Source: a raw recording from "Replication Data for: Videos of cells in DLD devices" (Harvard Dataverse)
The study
The authors run human MDA-MB-231 breast cancer cells in suspension through a deterministic lateral displacement (DLD) device, a microfluidic post array designed to sort flowing particles by size. The device drawing is marked 'DC 16UM', inferred to mean a 16 µm critical diameter. The deposit has three videos: array entrance, array exit and outlet reservoirs. They show different places in the device, not replicates, and are not known to be simultaneous.

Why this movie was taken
It records the unsorted cells at the entrance. The cell inlet lies between two buffer inlets (upper one mostly cropped away); flow is left to right. Grey is inferred to be transmitted light; the regular round objects are fixed posts. Green marks cells as coloured by the authors, whether by fluorescence or digital highlighting is not recorded. Inlet names, yellow bars between inlets and the 500 µm scale bar are overlays. About 3.9 µm per pixel; 200 frames, about 20 per second of playback (0 to 10 s); real interval, duration and flow rate are unknown. No treatment or stimulus is recorded. The movie is cropped, compressed and shrunk, with repeated frames removed; illumination falls off at right. Cells can move half a post spacing or more per frame, so following individuals may be difficult.

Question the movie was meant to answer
Where do unsorted cells enter the post array, and how do they travel through its first part?

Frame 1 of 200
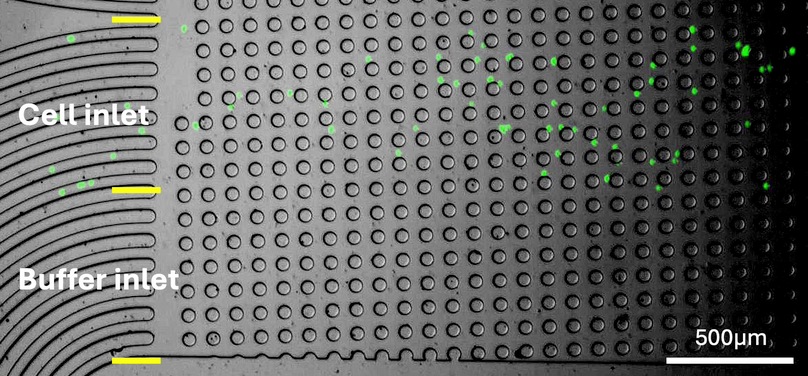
Human MDA-MB-231 breast cancer cells, detached from any surface, are being carried as passive cargo into a post array, where their size and stiffness, rather than any crawling, should determine their route. In DLD devices generally, flow is laminar, so the cell suspension stays a distinct stream between the cell-free buffer streams, mixing little. Each post splits the flow: a cell smaller than the critical diameter (here probably 16 µm) follows the fluid and zigzags between rows, while a larger one is bumped repeatedly along the tilted row. MDA-MB-231 cells imaged singly elsewhere measured about 18–22 µm and were the most deformable of three breast cancer lines (PMC10786721), so squeezing could let some behave as smaller particles and split one population between both modes. This movie probes how they enter, before much sorting can accumulate.

The array is already loaded. Roughly fifty marked cells lie in the feed channels and among the posts, nearly all in the band fed by the cell inlet, while the lower buffer stream is essentially empty. They are sparser in the first post columns than farther in, suggesting uneven delivery. Most look single and compact, but some touch, and one larger patch far downstream may be a cluster, which would behave as a bigger particle. The marker locates cells; it does not report viability. One frame cannot show paths or whether cells beside posts are stuck.

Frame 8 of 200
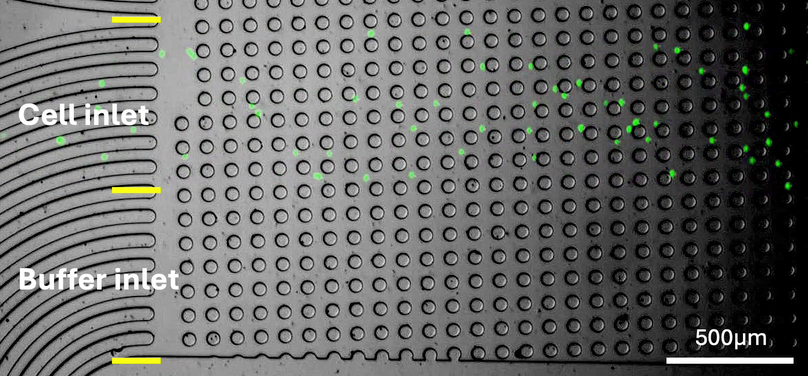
The flow is carrying the cells through the array quickly, and those that had seemed parked beside posts were in transit: nearly every position has been refilled by other cells, with no convincing sign of lasting adhesion. Cells move unevenly, advancing only slightly beside a post and then jumping through a gap, as expected where fluid slows against a post surface. The large downstream patch travelled out of view still grouped, which supports a loose cluster, though overlapping cells remain possible.

A small group left the lowest cell-inlet channel and now lies well inside the array, strung out over several post spacings. Its cells probably entered streamlines of different speed. They kept nearly the same lateral position, and the lower buffer stream stays essentially empty, so little sorting is evident yet. A new elongated pair, probably touching cells, slowed and turned on leaving its channel, probably because the flow widens there. Arrivals like these support the uneven delivery suggested earlier.

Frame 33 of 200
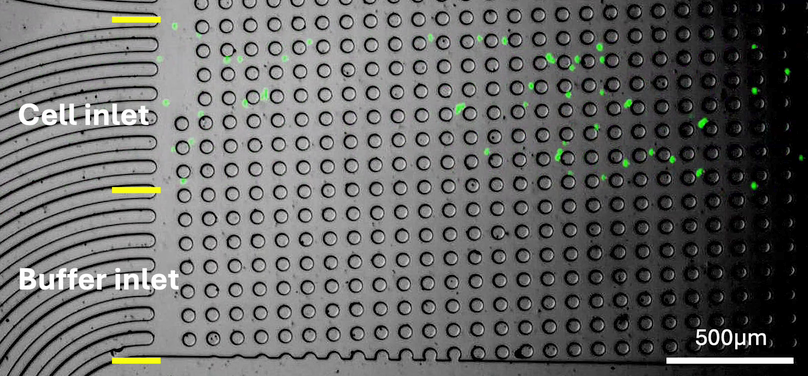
Two probable cell pairs now travel one behind the other along the upper side of the same post row, the route expected of particles too large to slip through. The leader can be followed for about seventeen columns and the trailing one for about eleven from near the entrance, both at a little under one column per frame. Each stays whole, climbs over a post, dips into the next gap and is met by the next post, so shear did not separate them and the tilted row carries them sideways with it. Cells simply following the fluid should have sunk toward that row and begun to pass beneath it. Their size is not measured, but bumping now explains the path better than simple transport.

Delivery comes in bursts, and the array carries each burst downstream as a loose swarm. Between frames 8 and 33, groups of cells repeatedly filled the cell-inlet channels and then emptied into the posts. Now the channels hold almost none, a few cells sit at their mouths, and a sparse stretch separates the newest arrivals from the main swarm. Clumping or settling upstream could cause this, but the source is out of view.

The lower edge of the cell band remains near the inlet boundary and the lower buffer stream stays free of marked cells, so the laminar streams hold and no clear size separation has appeared.

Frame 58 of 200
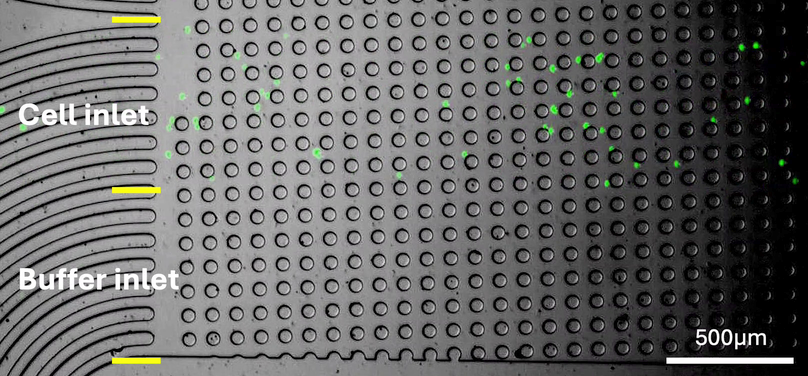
The two probable cell pairs finish crossing the array still on the upper side of their row, which is strong evidence of bumping. The leader leaves at about frame 41 and the trailing one, tentatively, at about frame 52 after some fourteen more columns at about 0.8 column per frame. Each has now held one lane past more than twenty posts, climbing every post and dipping beyond it, while the tilt lifted it nearly one row spacing. The tilt carries a row sideways by only about one row spacing across this view, so bumped and flow-following cells can diverge no more than that here. Most of the band therefore looks unsorted even while individual particles take different routes.

The array has largely exchanged its cargo. Cells came through the inlet channels in another uneven pulse, gathering at the channel mouths midway through the interval and then thinning. By now they form a small entering group and a downstream swarm, with only a few between. The pattern's return supports irregular supply, not cells trapped and released by the posts.

Marked cells still stay above the lower buffer boundary. Their more solid look downstream follows the darker illumination and need not mean they differ.

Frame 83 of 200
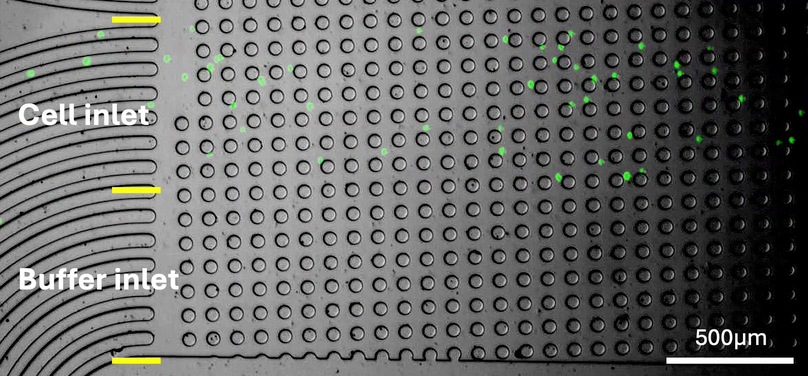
The supply of cells varies across the inlet as well as over time. One pulse entered through both the upper and lower parts of the cell inlet about midway through the interval; after a brief thinning, the next came mainly through the upper channels, and it now forms the group among the first posts. Meanwhile, cells at matching distances from the post rows keep nearly the same speed, varying by no more than about a tenth, so the flow is steady while the number of cells it carries fluctuates. That favours patchy suspension upstream over a surging pump.

One patch, probably attached cells, shows a lane setting speed. It first runs between two rows at about two columns per frame. Once the rising row below meets it, it slows to under one, but it does not pass through: it keeps to that row's upper side for about eight columns until it leaves whole. This is again what bumping of a large particle predicts.

Marked cells in the array remain above the lower buffer boundary. Because cells start at many lateral positions, sorting must move them farther than this initial spread before position alone reveals size.

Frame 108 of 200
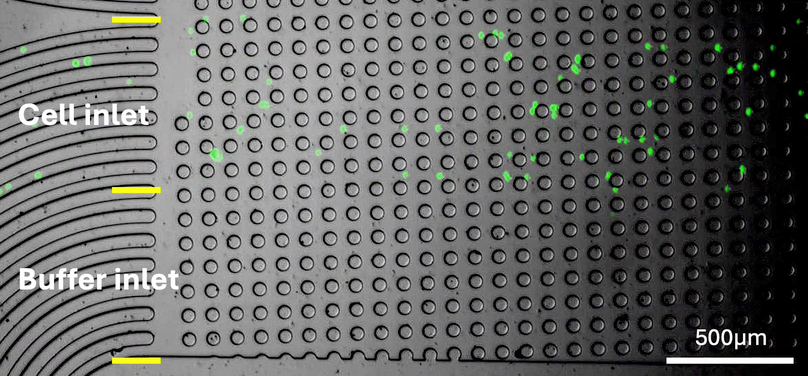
One elongated patch, probably two attached cells, passes from free flow to bumping as it crosses the array. It leaves the lowest cell-inlet channel, runs between two rows at about two columns per frame, then slows to under one when the rising row below meets it. From there it rides that row's upper side for about nine columns and stays whole. Higher up, a compact mark only moderately larger than its neighbours, tentatively followed for about fifteen columns, also keeps above one row at about 0.6 column per frame, so bumping may not be limited to obvious clumps.

The lower cell-inlet channels now supply much of the pulse, so the earlier upward bias was temporary. Midway through the interval several cells crowded these channels while another group left the uppermost ones. Some then formed a loose file between the same two post rows near the band's lower edge, as expected when laminar flow carries cells from neighbouring starting points along the same lane. Delivery has since thinned again, leaving a large patch, probably a cluster, among the first posts.

A faint marked object now lies about one row below the inlet boundary. It may be a dim cell or fragment following the fluid downward, but one weak mark does not demonstrate sorting; the rest of the band keeps its edge.

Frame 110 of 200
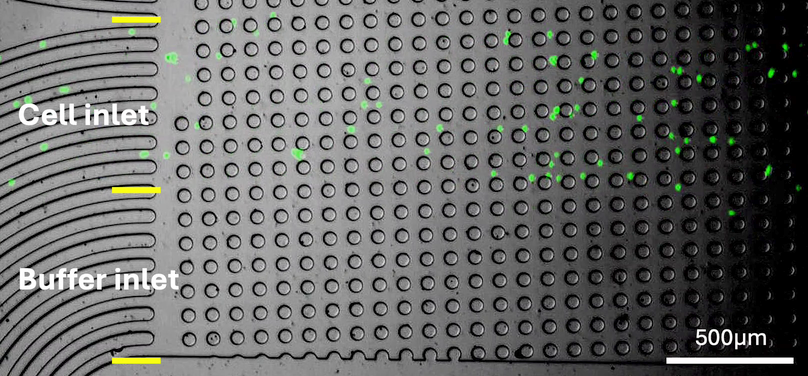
The cells pass through the same posts at very different speeds, as expected when each cell's speed depends on how close its streamline runs to a post. Single cells between rows jump about two columns per frame. The large patch among the first posts manages more than one and a half and stays intact, while the elongated patch riding a row near the downstream edge averages only about half a column as it climbs past a post. A tight group of about five cells spreads from roughly one and a half to two and a half columns, so these cells were neighbours rather than an attached clump.

The opposite happens at the entrance: two cells leave an upper channel and close into one patch, probably because the leader slows first where the flow widens. Some apparent pairs may therefore form here. More cells follow in the channels.

The faint object below the inlet boundary now looks like a cell, its marker stronger as it advances about five columns. It holds its lane, so it shows no zigzag.

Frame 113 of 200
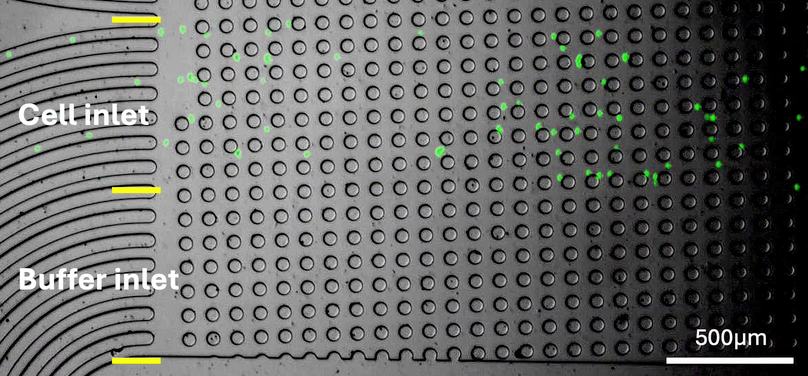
Attachment, flow position and post contact are now easier to tell apart. The two cells that closed into one patch on leaving an upper channel have separated, ending more than one column apart among the first posts, so they were touching or overlapping briefly, not bound. The large patch behaves differently: it crosses almost six columns in three frames, nearly two per frame, and stays whole, which strengthens the case for a real cluster. Its size evidently does not make it slow, so lane position probably matters more to speed.

Near the band's lower edge, one cell, tentatively followed, slows frame by frame and almost stops at a post's upstream face. There it looks stretched across the flow, probably because fluid splits around the post and pulls it both ways, though a second cell could be overlapping.

The elongated patch that had lingered near the downstream edge moved on and left, so it was not stuck. The cell below the inlet boundary also left in its lane. Behind them, a new pulse enters mainly through the upper channels.

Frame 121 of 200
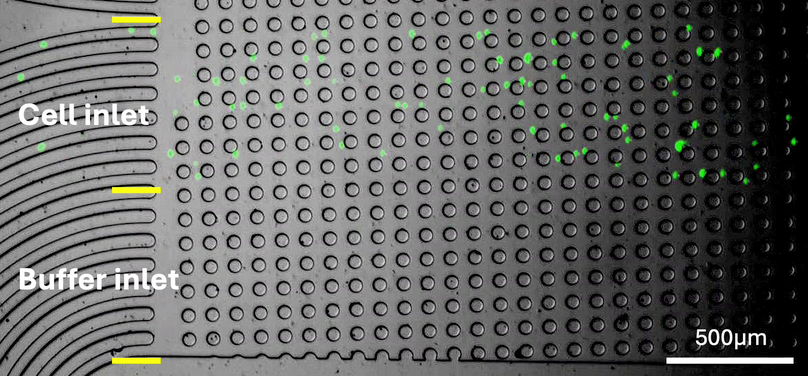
A post can divide neighbouring cells between lanes, and that changes the last note: the "stretched cell" near the band's lower edge was probably two cells touching or overlapping. One frame later, one mark had slipped beneath the post while the rest passed above, and the lower one then left in the next lane down. This is a candidate zigzag step, but a single brief track does not establish that cell's size.

The large cluster remains whole over about ten columns, yet slows from nearly two columns per frame to under one. It also lies closer to the posts below it, probably because the tilted row rises into its path. It then keeps to their upper side, as bumping predicts, although slow near-post flow would look similar.

Higher up, a trailing cell catches another, they appear as one patch, then part again, so brief contact occurs inside the array too. The upper-channel pulse has entered, leaving few cells in the channels.

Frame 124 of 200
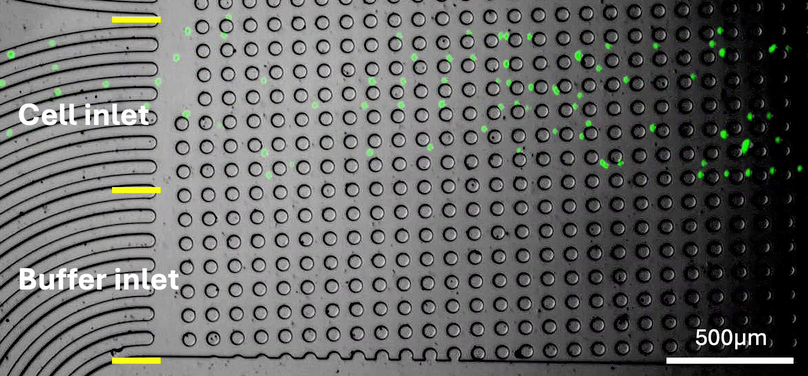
The same post row now appears to part large from small cargo. The cluster keeps to the row's upper side, staying whole while crossing nearly three columns at just under one per frame, so its slowing has levelled off. Several columns upstream, three single cells approach that row from above, and in these tentative tracks they sink about half a row spacing and slip beneath successive posts. The trailing one pauses against a post's upstream face before going under, and two then close into one patch. Bumping for the cluster and zigzagging for single cells would predict this contrast, but they met the row at different points and cell size is not measured.

A cell moving about two columns per frame catches the cluster, touches or overlaps it briefly, then appears beyond it. It was probably overtaking in the faster mid-gap flow, so brief contact did not enlarge the cluster. A modest new pulse fills mainly the upper and middle cell-inlet channels.

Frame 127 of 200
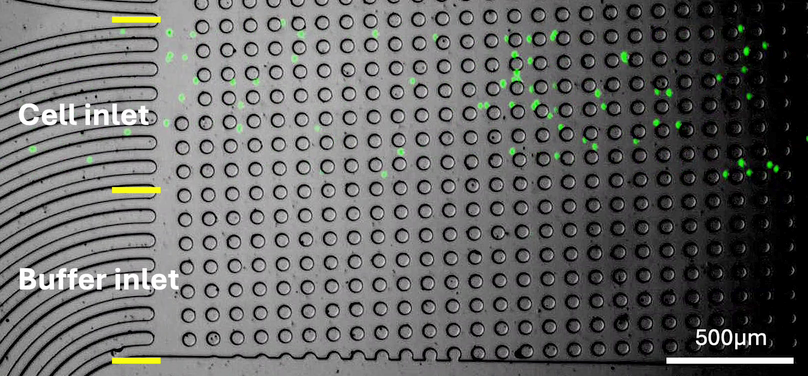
The cluster has now carried its lane to the end of the visible array: it stays whole at about one column per frame and leaves still on the upper side of the same post row. The patch formed by two of the single cells beneath that row resolves into separate marks one frame later, so their contact was brief. They race on below the row, although crowding then makes identities uncertain. The contrast still fits bumping versus zigzagging without proving it. By now two cells dip into gaps of the next row down, but none is seen below it.

Nearer the entrance, two cells in adjacent lanes give unusually clear tracks. Both hold their lateral position for about five columns, and the upper pulls ahead at nearly two columns per frame against about one and a half. Cells can thus disperse lengthwise without being sorted sideways.

The latest pulse has emptied from the upper channels into the first posts, followed by a few lower-channel cells.

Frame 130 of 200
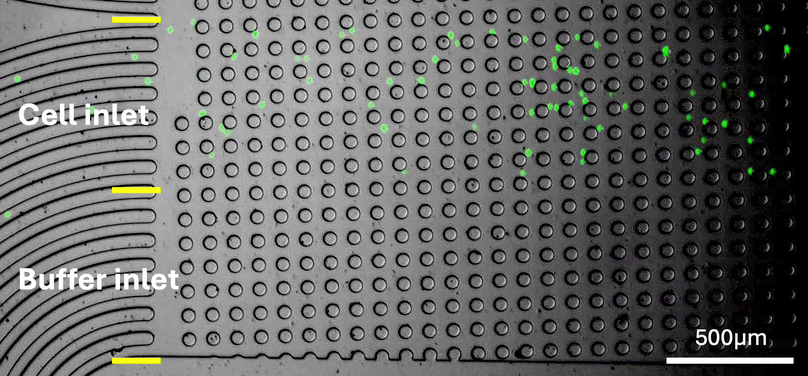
A large patch, probably attached cells, gives another clear bumping path. It reaches a post's upstream face, rises over the upper side, drops slightly into the gap and climbs over the next post in the same row. It stays whole at only about half a column per frame, as expected if the posts push it into slow near-surface flow, although its size is unmeasured.

Lower in the band, two cells tentatively followed meet at one post, the follower having caught up with a slower leader. They sit on either side of its upstream face, where the flow divides, but neither has passed, so their routes remain open.

The two clear lane-holding cells, probably those of the last note, hold their lateral position, but the lower now gains on the upper. The tilted rows explain this: the lower cell is approaching mid-gap, where flow is fastest, at about two and a half columns per frame, while the upper has passed mid-gap and slows as the next row rises toward it. Mid-array, the crowded swarm spreads as contacts come and go, while the lower buffer region of the array stays free of cells.

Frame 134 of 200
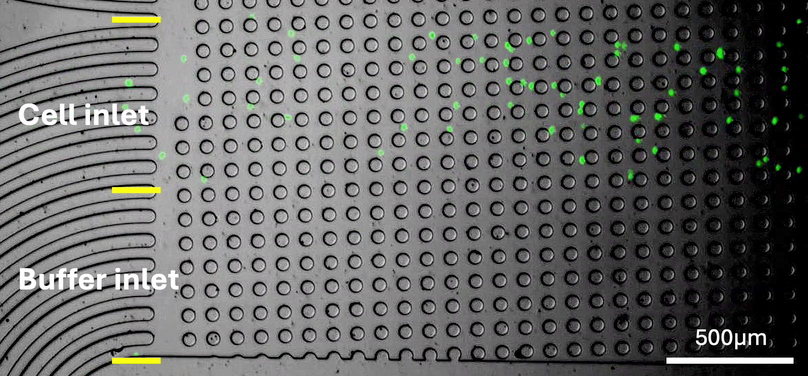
One post has now divided two neighbouring cells into different lanes, settling the routes left open in the last note. The upper cell passes over it and advances at just under one column per frame along the upper side of the same row, slowing again at another post's upstream face. The lower cell slips beneath and accelerates to about two columns per frame, probably because it enters faster flow nearer mid-gap. This fits bumping versus zigzagging, but starting positions a few micrometres apart could give the same split in cells of equal size.

The large patch passes two more posts, climbing over each and dipping into the gap beyond. It stays whole at about half a column per frame, strengthening the bumping interpretation. A single cell behind the divided pair stalls and sinks along a post's upstream face, its route undecided.

At the entrance, delivery remains thin; one cell from the lowest cell-inlet channel joins the first posts just above the buffer boundary.

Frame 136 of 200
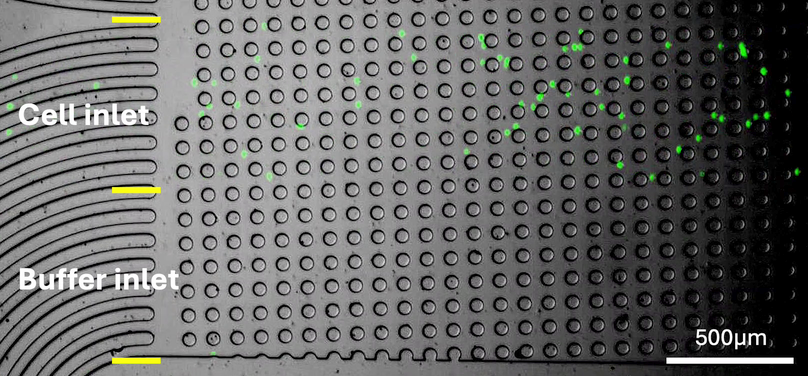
The cell whose route was undecided has slipped beneath its post and runs on under that row, a candidate zigzag step. The upper cell of the divided pair instead passes over one post and stalls against the next at about half a column per frame, while a cell farther from the posts overtakes it. The large patch climbs over another post and dips beyond it, still whole, adding to the bumping evidence.

Near the band's lower edge, one patch splits: a dim cell speeds ahead while the other rides slowly over a post. Higher up, two close pairs resolve into four cells, and the leaders pass a slower cell beside a post. These contacts were brief, and lane position probably explains much of the speed difference.

One weak mark leaves the lowest buffer channel and follows the bottom wall. It is probably a stray cell or fragment already in the buffer feed, so the buffer stream is not wholly clean, but this is not sorting. A modest group enters from the upper and middle cell-inlet channels.

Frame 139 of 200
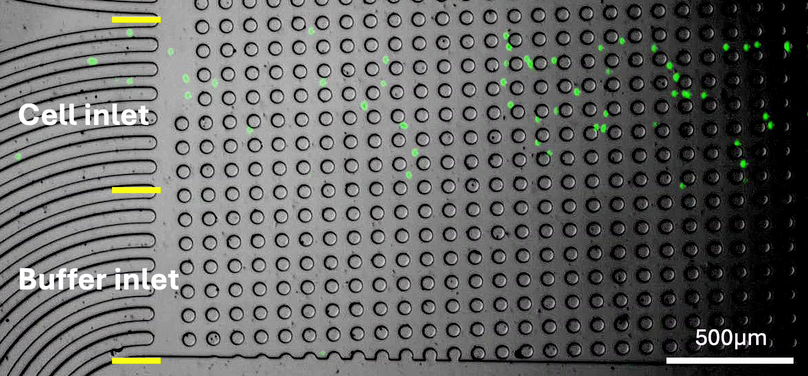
The same post row again gives neighbouring cells different routes. The cell that stalled last time climbs over the next posts on the row's upper side at just under one column per frame. The cell that had slipped beneath settles near mid-gap, reaches almost two columns per frame and draws level just below it. This adds to the bumping-versus-zigzagging contrast, though slightly different starting streamlines could still explain it.

At the band's lower edge, another cell nearly stops at a post's upstream face, slides under it and speeds up in the next lane down, about level with the inlet boundary. This is another candidate zigzag step. The large patch appears to reach the edge of view still above its row, but a faster cell passing close by makes its track uncertain.

The stray mark from the buffer inlet follows the bottom wall at about one and a half columns per frame. The modest inlet pulse reaches the first posts mainly from the upper channels.

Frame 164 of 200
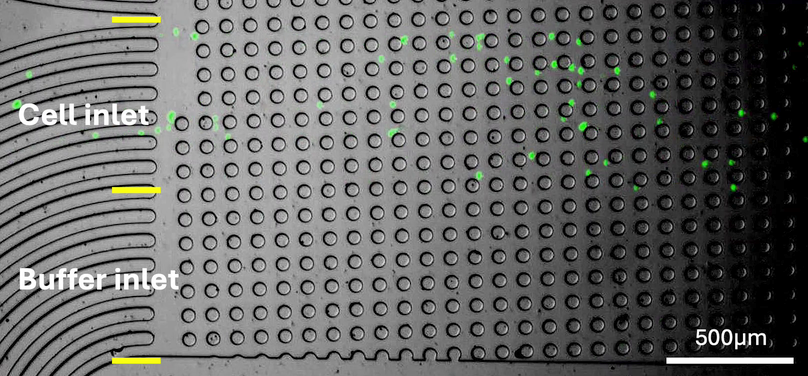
The array has exchanged most of its cargo again, and a large patch, probably attached cells, gives another bumping path. It can be followed from the mouth of a lower cell-inlet channel past about seventeen post columns, averaging about one column per frame. It stays against the upper upstream faces of posts in one row and shifts with the tilt, as expected if each post pushes it back into the same lane. A smaller elongated patch behind takes the same row more slowly, at roughly 0.7 column per frame, turning as it climbs over each post and straightening in the gaps. Both entered close to that row, so starting lane could contribute to the route as well as size.

Delivery stays patchy in time and position: a pulse entered mainly through the upper channels and moved downstream, supply thinned, and several cells now crowd a middle channel and its mouth. The cell band still ends near the inlet boundary. The stray mark on the bottom wall is gone without clear followers, supporting a rare contaminant.

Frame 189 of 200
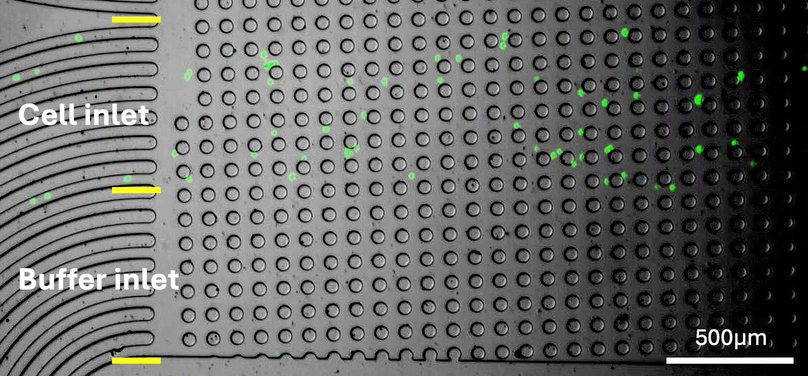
Three probable groups of attached cells now follow post rows, two of them to the end of the view, while single cells take faster lanes. The large patch of the last note leaves at about frame 173 in its row, and its slower follower leaves at about frame 188 after more than twenty columns in the same row. A new large patch from the crowded middle-channel mouth crosses about twenty columns, staying whole at a steady rate of about one column per frame. It stays above one row throughout and shifts with the tilt. Repeated displacement by posts would produce these routes, though size remains unmeasured.

Smaller marks that crowded the entrance probably ran ahead: by frame 172, about six formed a loose file between the same two rows, well downstream of the new patch. Their faster mid-gap lane, rather than size alone, could explain the difference.

Later pulses entered across the inlet but most heavily through its middle and lower channels; a smaller upper supply leaves a tight group among the first upper posts, and whether its cells are attached is unclear. The band still ends near the inlet boundary, so sorting has not visibly separated the population.

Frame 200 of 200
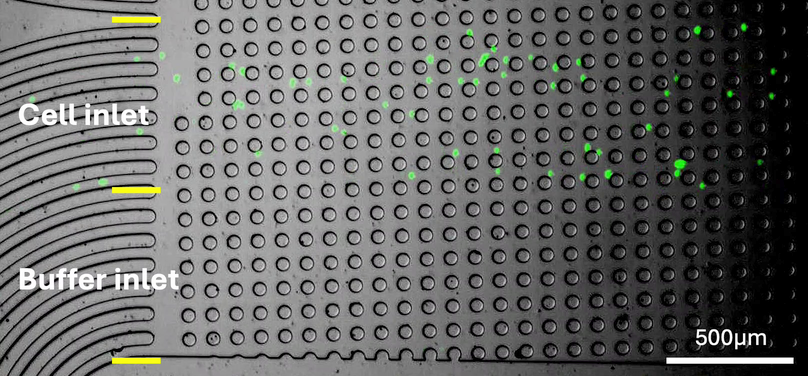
The flow ends the movie sending some probable attached cells along post rows, but size alone does not guarantee that route. Low in the band, another large patch, tentatively followed, runs between two rows at nearly two columns per frame, meets a post's upstream face and almost stalls for about three frames. It then slips beneath that post and speeds up again to about two columns per frame in the next lane down. A slender or deformable group, or one arriving low on the post, could pass where a bulkier one would be bumped.

An elongated pair, tracked through about eight columns in the downstream half, stays whole at just under one column per frame and returns repeatedly to the upper upstream faces of posts in one row, as bumping predicts. The last note's large patch leaves intact at about one column per frame, still shifting with the tilt. The tight upper group probably contains a cohesive core: it crosses about nine columns along one row's upper side while changing shape as neighbours come and go.

An upper-channel pulse has passed into the array, leaving few cells behind it. Cells still enter across the cell-inlet band, and the lower buffer region stays clear; the expected size separation must develop farther downstream.

